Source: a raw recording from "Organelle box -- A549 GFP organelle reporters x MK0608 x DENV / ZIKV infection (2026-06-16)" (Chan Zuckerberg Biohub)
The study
Live human A549 lung adenocarcinoma cells carrying one GFP organelle marker and one mCherry virus reporter are imaged with or without dengue or Zika virus, and with the replication inhibitor MK-0608 or its solvent DMSO.

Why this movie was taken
It is one of 16 fields of well C6 (Zika virus plus DMSO vehicle). With this marker, other wells are uninfected with DMSO, uninfected with 30 uM MK-0608, or Zika-infected with MK-0608. Top left: GFP-G3BP1, a stress granule marker (maximum projection, which may not span the whole cell depth). Top right: label-free phase, one plane. Bottom left: mCherry pAL17, a ZIKV translocation sensor; from general knowledge, such sensors are anchored in the endoplasmic reticulum and move into the nucleus once cut by the viral protease. Bottom right: merge, GFP green, mCherry magenta. Spinning-disk confocal, 0.353 µm per pixel. Only 4 frames, at 0, 6, 12 and 18 h after the first; filming began a few hours after virus addition, dose not given. Cells can move, divide or detach unseen between frames. Contrast is fixed, gamma 0.7; bright parts can saturate. Bleaching, drift and focus are uncorrected.

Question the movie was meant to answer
Do the distributions of G3BP1 and the virus sensor, or the cells' appearance, change over 18 h in this virus-exposed, vehicle-treated field, and if so when and in which cells?

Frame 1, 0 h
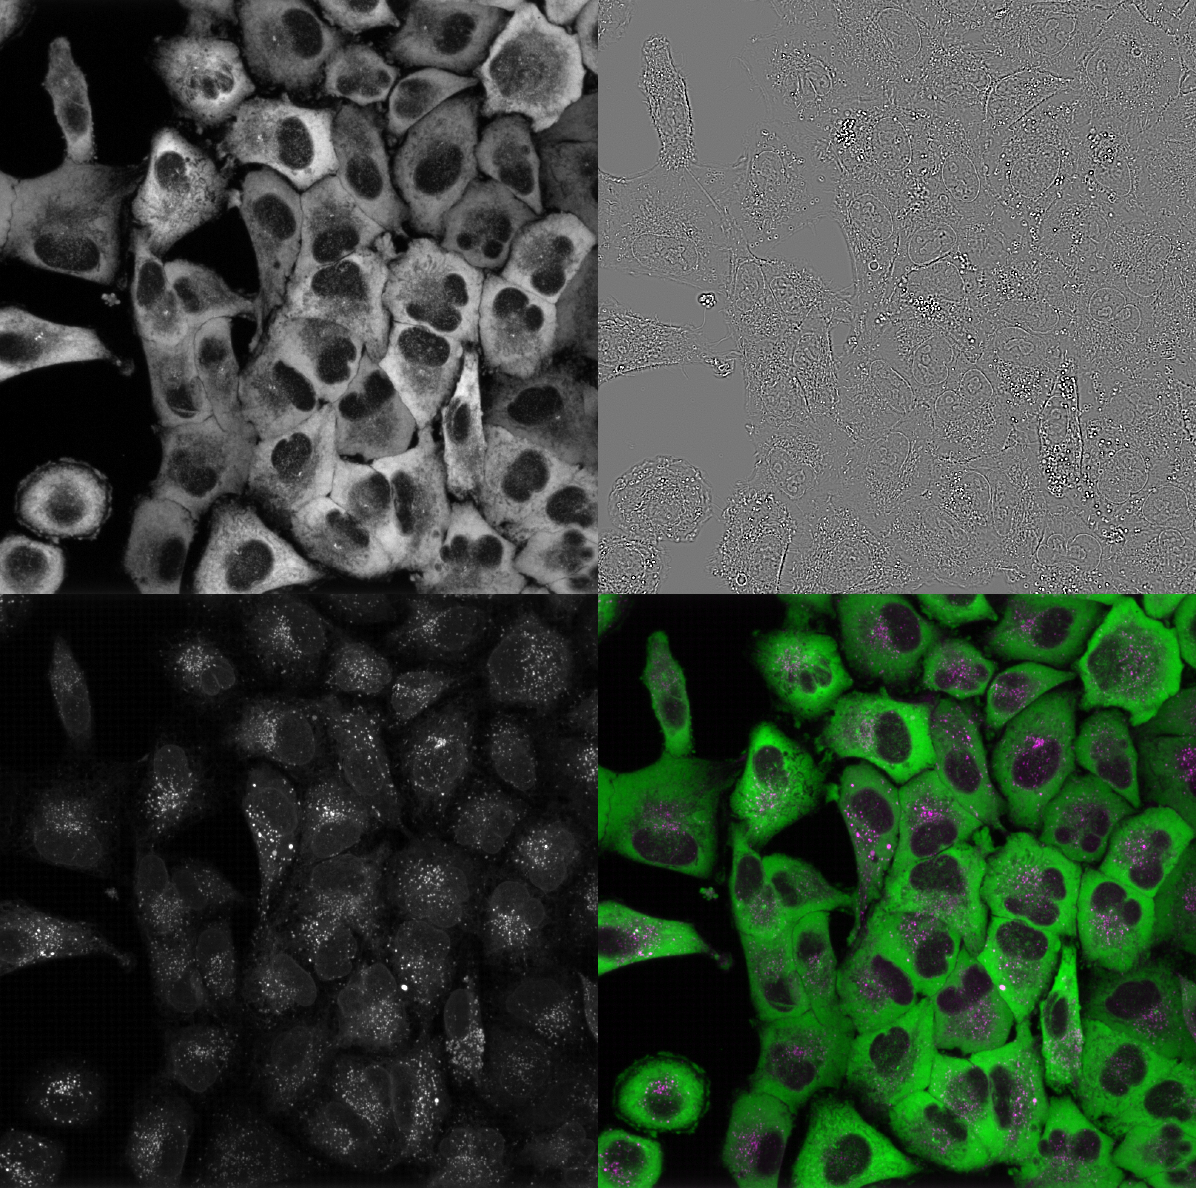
These A549 lung epithelial cells appear to be in a largely unstressed baseline state, with no clear sign yet of viral protease activity. G3BP1 is an RNA-binding protein that normally stays dispersed in the cytosol. When translation initiation stalls, it condenses with untranslated mRNA into stress granules, a response that flaviviruses are known to dampen in other work. Here GFP-G3BP1 fills the cytoplasm evenly and is largely excluded from nuclei; a few cells hold tiny perinuclear specks, too sparse to call a stress response.

Zika translates its polyprotein at the ER and cuts it with NS2B-NS3 protease, which should also free the mCherry sensor to enter nuclei. The sensor now forms a faint cytoplasmic haze with perinuclear puncta, and some nuclear outlines are visible, but no nucleus stands out as strongly filled. The puncta are possibly sensor accumulated in lysosomes, since mCherry resists degradation there.

The cells form a packed, spread sheet beside open substrate, with a few isolated or rounded cells at its edge. Several nuclei are lobed or indented, which could reflect early viral remodelling but also occurs in uninfected A549 cells. With vehicle only, viral RNA synthesis is free to proceed, so later frames test whether, and in which cells, infection becomes visible.

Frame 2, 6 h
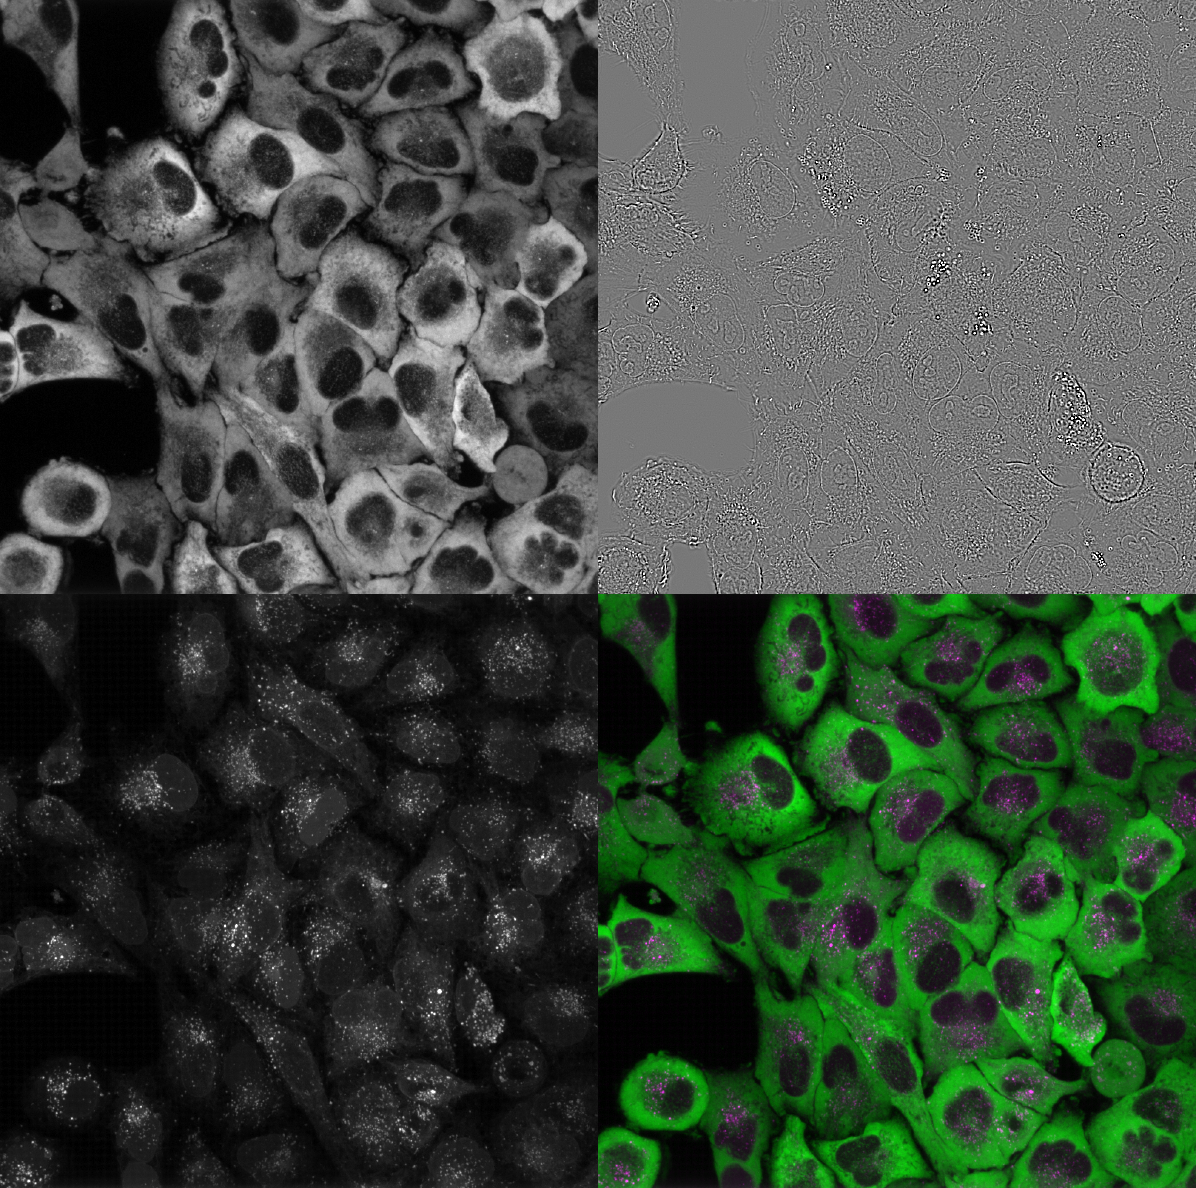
The cells have kept crawling and rearranging, with no visible stress granule response. Sheet cells have closed the small internal gap and shifted along the open edge, so many individual identities are uncertain after six hours. G3BP1 remains diffuse in the cytoplasm and excluded from most nuclei, with only fine specks. This fits continuing translation, but also viral suppression of granule assembly, so it cannot rule infection in or out.

The sensor still sits mostly in perinuclear puncta, but several nuclei now show a faint, even fill. This could be early protease-released mCherry, though the change is weak and background cleavage or focus could explain it.

Near the sheet's lower right, one cell is spherical, with G3BP1 spread throughout and sensor puncta around a darker centre. It is probably in mitosis, its nuclear envelope dispersed, although detachment or death is possible. The vesicle-laden narrow cell beside it has shortened, suggesting stress of unknown cause.

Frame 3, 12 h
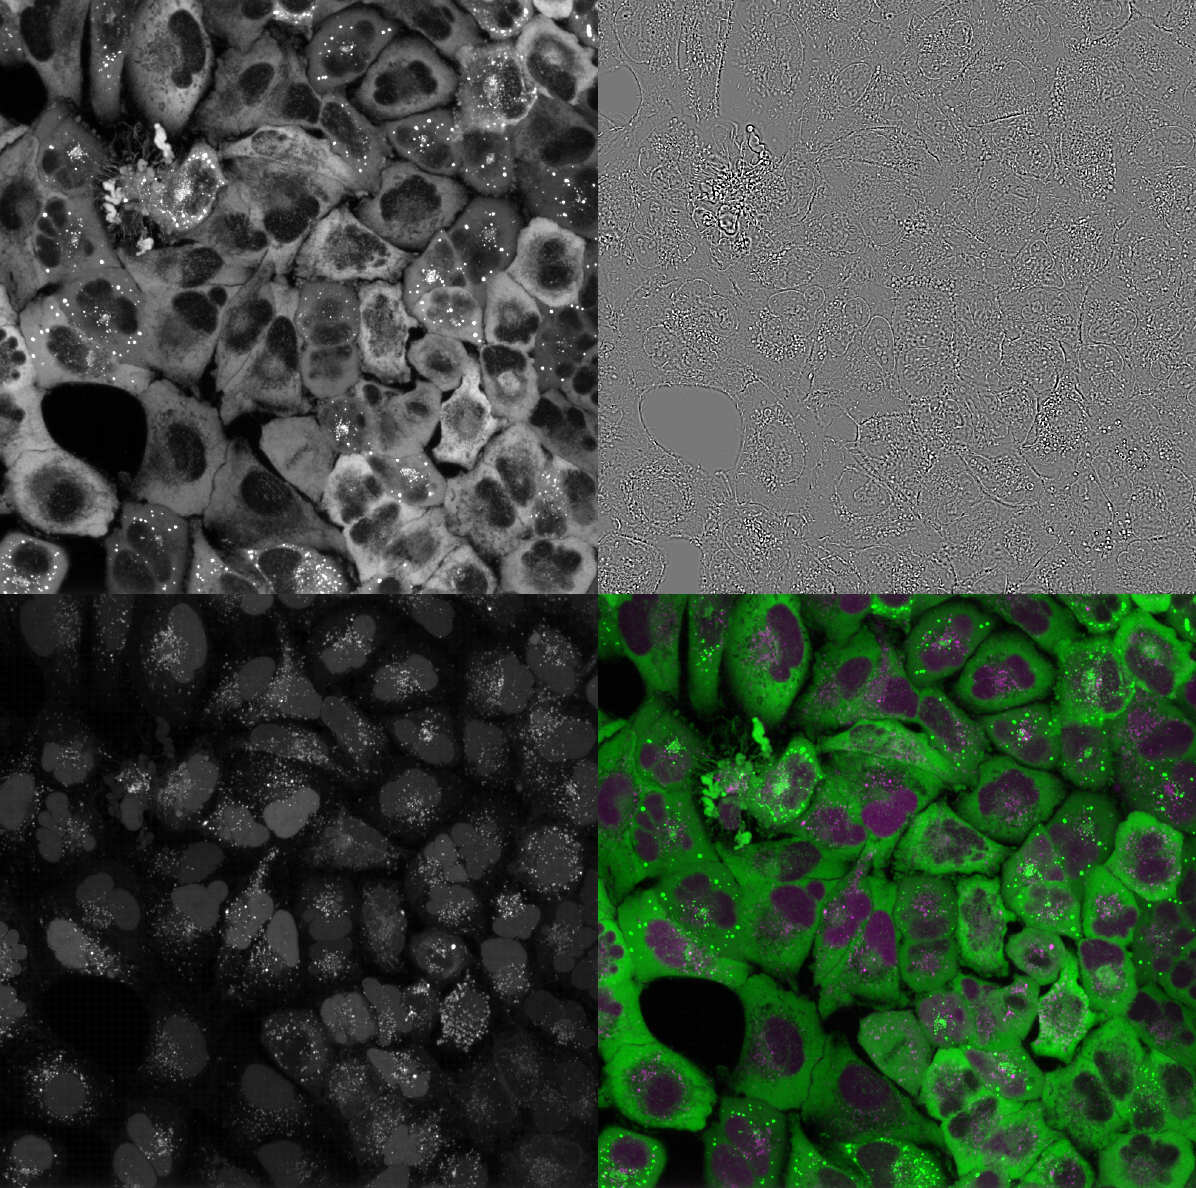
Viral protease has probably become active across much of the sheet between 6 and 12 h, and a subset of cells has condensed G3BP1. The sensor has redistributed: median nuclear signal has risen about 1.5-fold while the surrounding cytoplasmic haze has thinned, so the ratio between them has roughly doubled to 2.2. Uninfected vehicle cells still sit near 1, so release of ER-anchored sensor fits better than general accumulation.

In roughly 40% of cells, G3BP1 has condensed into bright round cytoplasmic foci, often with a cluster of finer specks beside the nucleus; few uninfected cells do this. Viral double-stranded RNA could be activating PKR, which stalls initiation and builds stress granules. It could instead activate RNase L, which in A549 cells given such RNA produces small G3BP1 bodies distinct from stress granules (PMC7008361). The juxtanuclear clusters lie where flavivirus replication compartments form in other work (PMC10754076), but could be small granules. Granule-bearing cells have nuclei at least as filled as others on average, yet some of the strongest sensor nuclei lie in cells without foci, so the two responses are only loosely coupled.

Near the upper left, cell material is blebbing and retracting, leaving fibres behind, probably a dying cell. It abuts a granule-bearing cell, and each contains its own sensor-filled nucleus, so they may be two cells. Lower down, a granule-free cell excludes G3BP1 from a central bar, probably a metaphase plate, so division continues.

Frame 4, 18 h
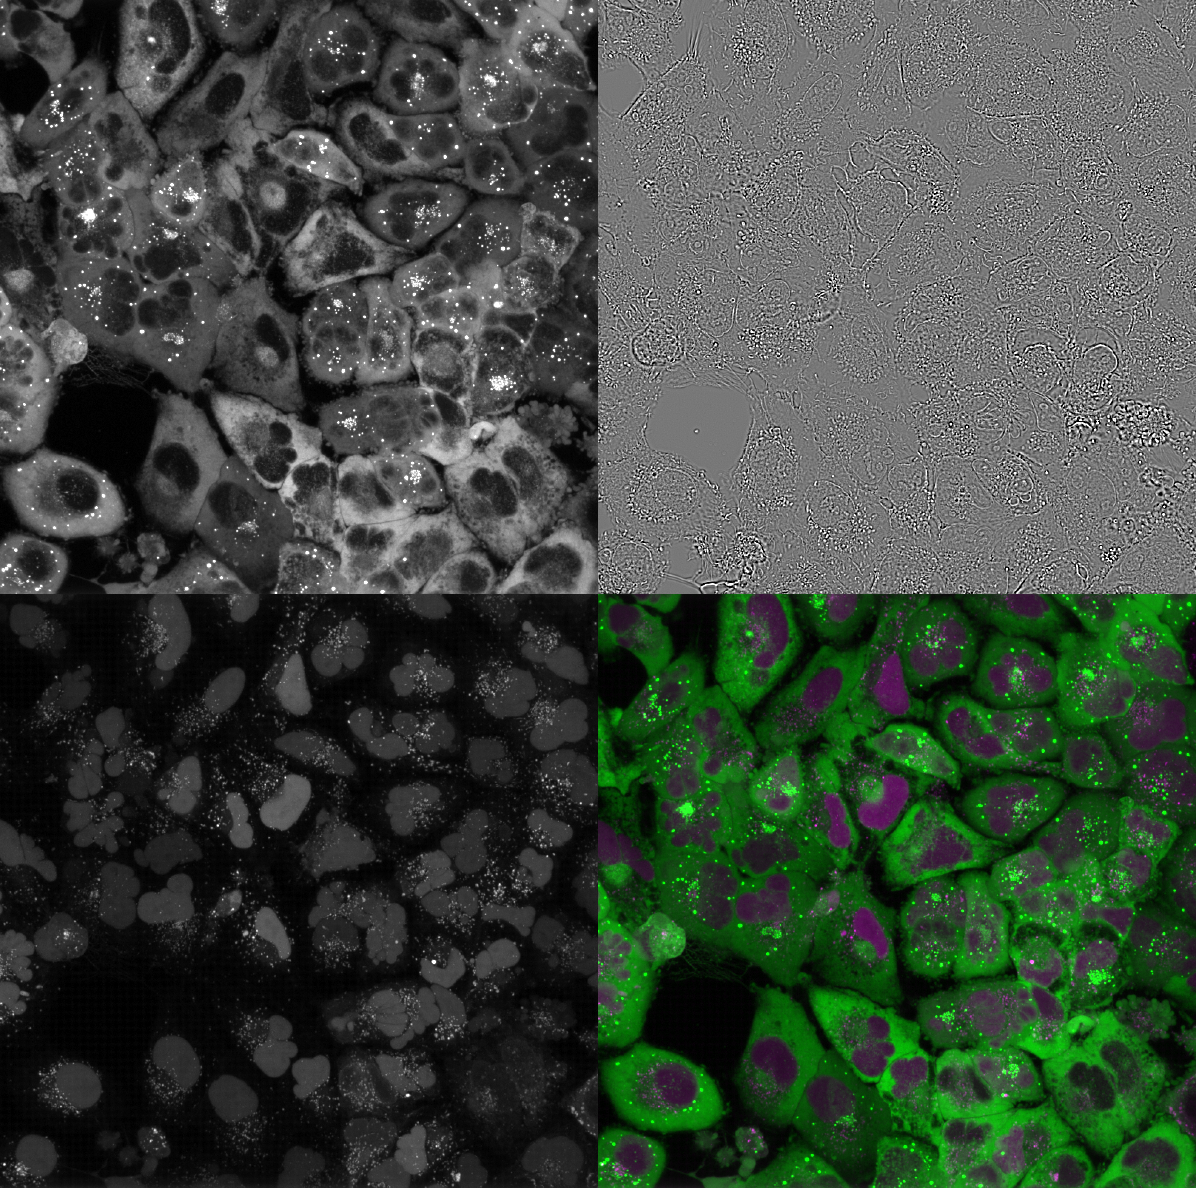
Infection appears to have advanced: more cells are condensing G3BP1, and some are probably dying. Foci now mark roughly half the cells, many with dense juxtanuclear clusters. The isolated cell below the gap was diffuse at 12 h and now carries scattered granules, so onset is staggered, probably reflecting different infection times or sensitivity to viral RNA. Persistence between frames cannot be judged at six-hour spacing.

Most nuclei remain filled with sensor. Their median signal has not risen, but the cytoplasmic haze has thinned by about 40%, taking the ratio to about 3.4; this fits continued cleavage of the ER pool, or loss of new sensor while released sensor stays nuclear. A small group of cells toward the lower right still has unfilled nuclei and few foci. The strongest sensor nuclei, near the sheet's centre, include some that curve around a round G3BP1-rich zone in cells with few or no granules. This probably is a viral replication compartment indenting the nucleus; Zika RNA binds G3BP1 and G3BP1 enters replication complexes in other work (PMC6613768), so recruitment there could limit granule assembly. Thicker central cytoplasm is an alternative.

The blebbing material seen at 12 h has gone, but a granule-bearing cell with filled nuclear lobes occupies the same spot, probably the survivor or its neighbour. A cell at the gap's upper edge has rounded beside a fan of fibres. Rounded bodies below the gap and blebbed remnants at the right edge suggest new deaths, though similar blebbed cells occur without virus.

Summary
Zika builds its proteins at the ER and cuts them with NS2B-NS3 protease, which should also release the mCherry sensor into nuclei. Separately, cells that sense viral RNA can gather G3BP1 into stress granules or related bodies. At 0 h the A549 cells looked unstressed, with diffuse cytoplasmic G3BP1 and sensor mostly in perinuclear puncta and haze. By 6 h the cells had rearranged and a few nuclei held a faint sensor fill, but granules were still absent. Between 6 and 12 h both systems changed: sensor left the cytoplasmic haze and filled many nuclei, and G3BP1 formed bright foci in roughly 40% of cells. Cell material beside a granule-bearing cell was blebbing, while another cell was probably dividing. By 18 h foci marked about half the cells, most nuclei remained filled, the haze had thinned further, and rounded bodies and remnants suggested further deaths. This fits viral protein production and a staggered RNA-sensing response through PKR, RNase L or both, although neither viral RNA nor either enzyme was imaged. Because both changes appear within one interval, their order is unresolved.

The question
Yes, all three change. The median nucleus-to-cytoplasm sensor ratio is about 1.0, 1.2, 2.2 and 3.4 at 0, 6, 12 and 18 h: ambiguous at 6 h, obvious in many cells at 12 h and present in most at 18 h. G3BP1 foci are absent at 0 and 6 h, apart from fine specks, and spread across the sheet at 12 and 18 h without being confined to its edge. Some of the strongest sensor nuclei lie in cells with few or no foci, though granule-bearing cells on average have nuclei at least as filled as the rest. A second field of this well changed the same way. Two uninfected vehicle fields and one uninfected MK-0608 field kept the ratio near 1 and formed few foci. One Zika field with MK-0608 reached only about 1.9 at 18 h, with foci in a few cells. The sensor and G3BP1 changes therefore depend on virus exposure, and their delay with inhibitor suggests they need replication, within the limits of single wells. Blebbing and rounding affect few cells and also occur without virus, so those deaths cannot be assigned. Six-hour gaps prevent exact onset times and most single-cell tracking.

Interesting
First, some cells with the brightest nuclear sensor keep G3BP1 diffuse or in a round zone beside a curved nucleus (12 and 18 h). Virus may be capturing G3BP1 at replication sites and limiting granule assembly. Confidence is low to moderate, since thicker cytoplasm could look similar. Staining for double-stranded RNA and NS3, with an arsenite challenge, would test it.

Second, nuclei look lobed and clustered by 18 h, some apparently several to one cytoplasm. Uninfected vehicle fields show strongly lobed, clustered nuclei at 18 h too, so this may be a trait of these cells or of crowding rather than of infection. Confidence that virus adds to it is low; the curved nuclei around G3BP1-rich zones are the better candidates. Lamin and membrane labels, filmed every few minutes with and without virus, would distinguish these.

Third, foci come as both large scattered bodies and dense juxtanuclear clusters of specks. These could be stress granules, RNase L-dependent bodies, which form in A549 cells given double-stranded RNA (PMC7008361), or stages of one assembly. Confidence is low. Staining for TIA1, poly(A) RNA and viral RNA, plus PKR and RNase L knockouts, would test it.

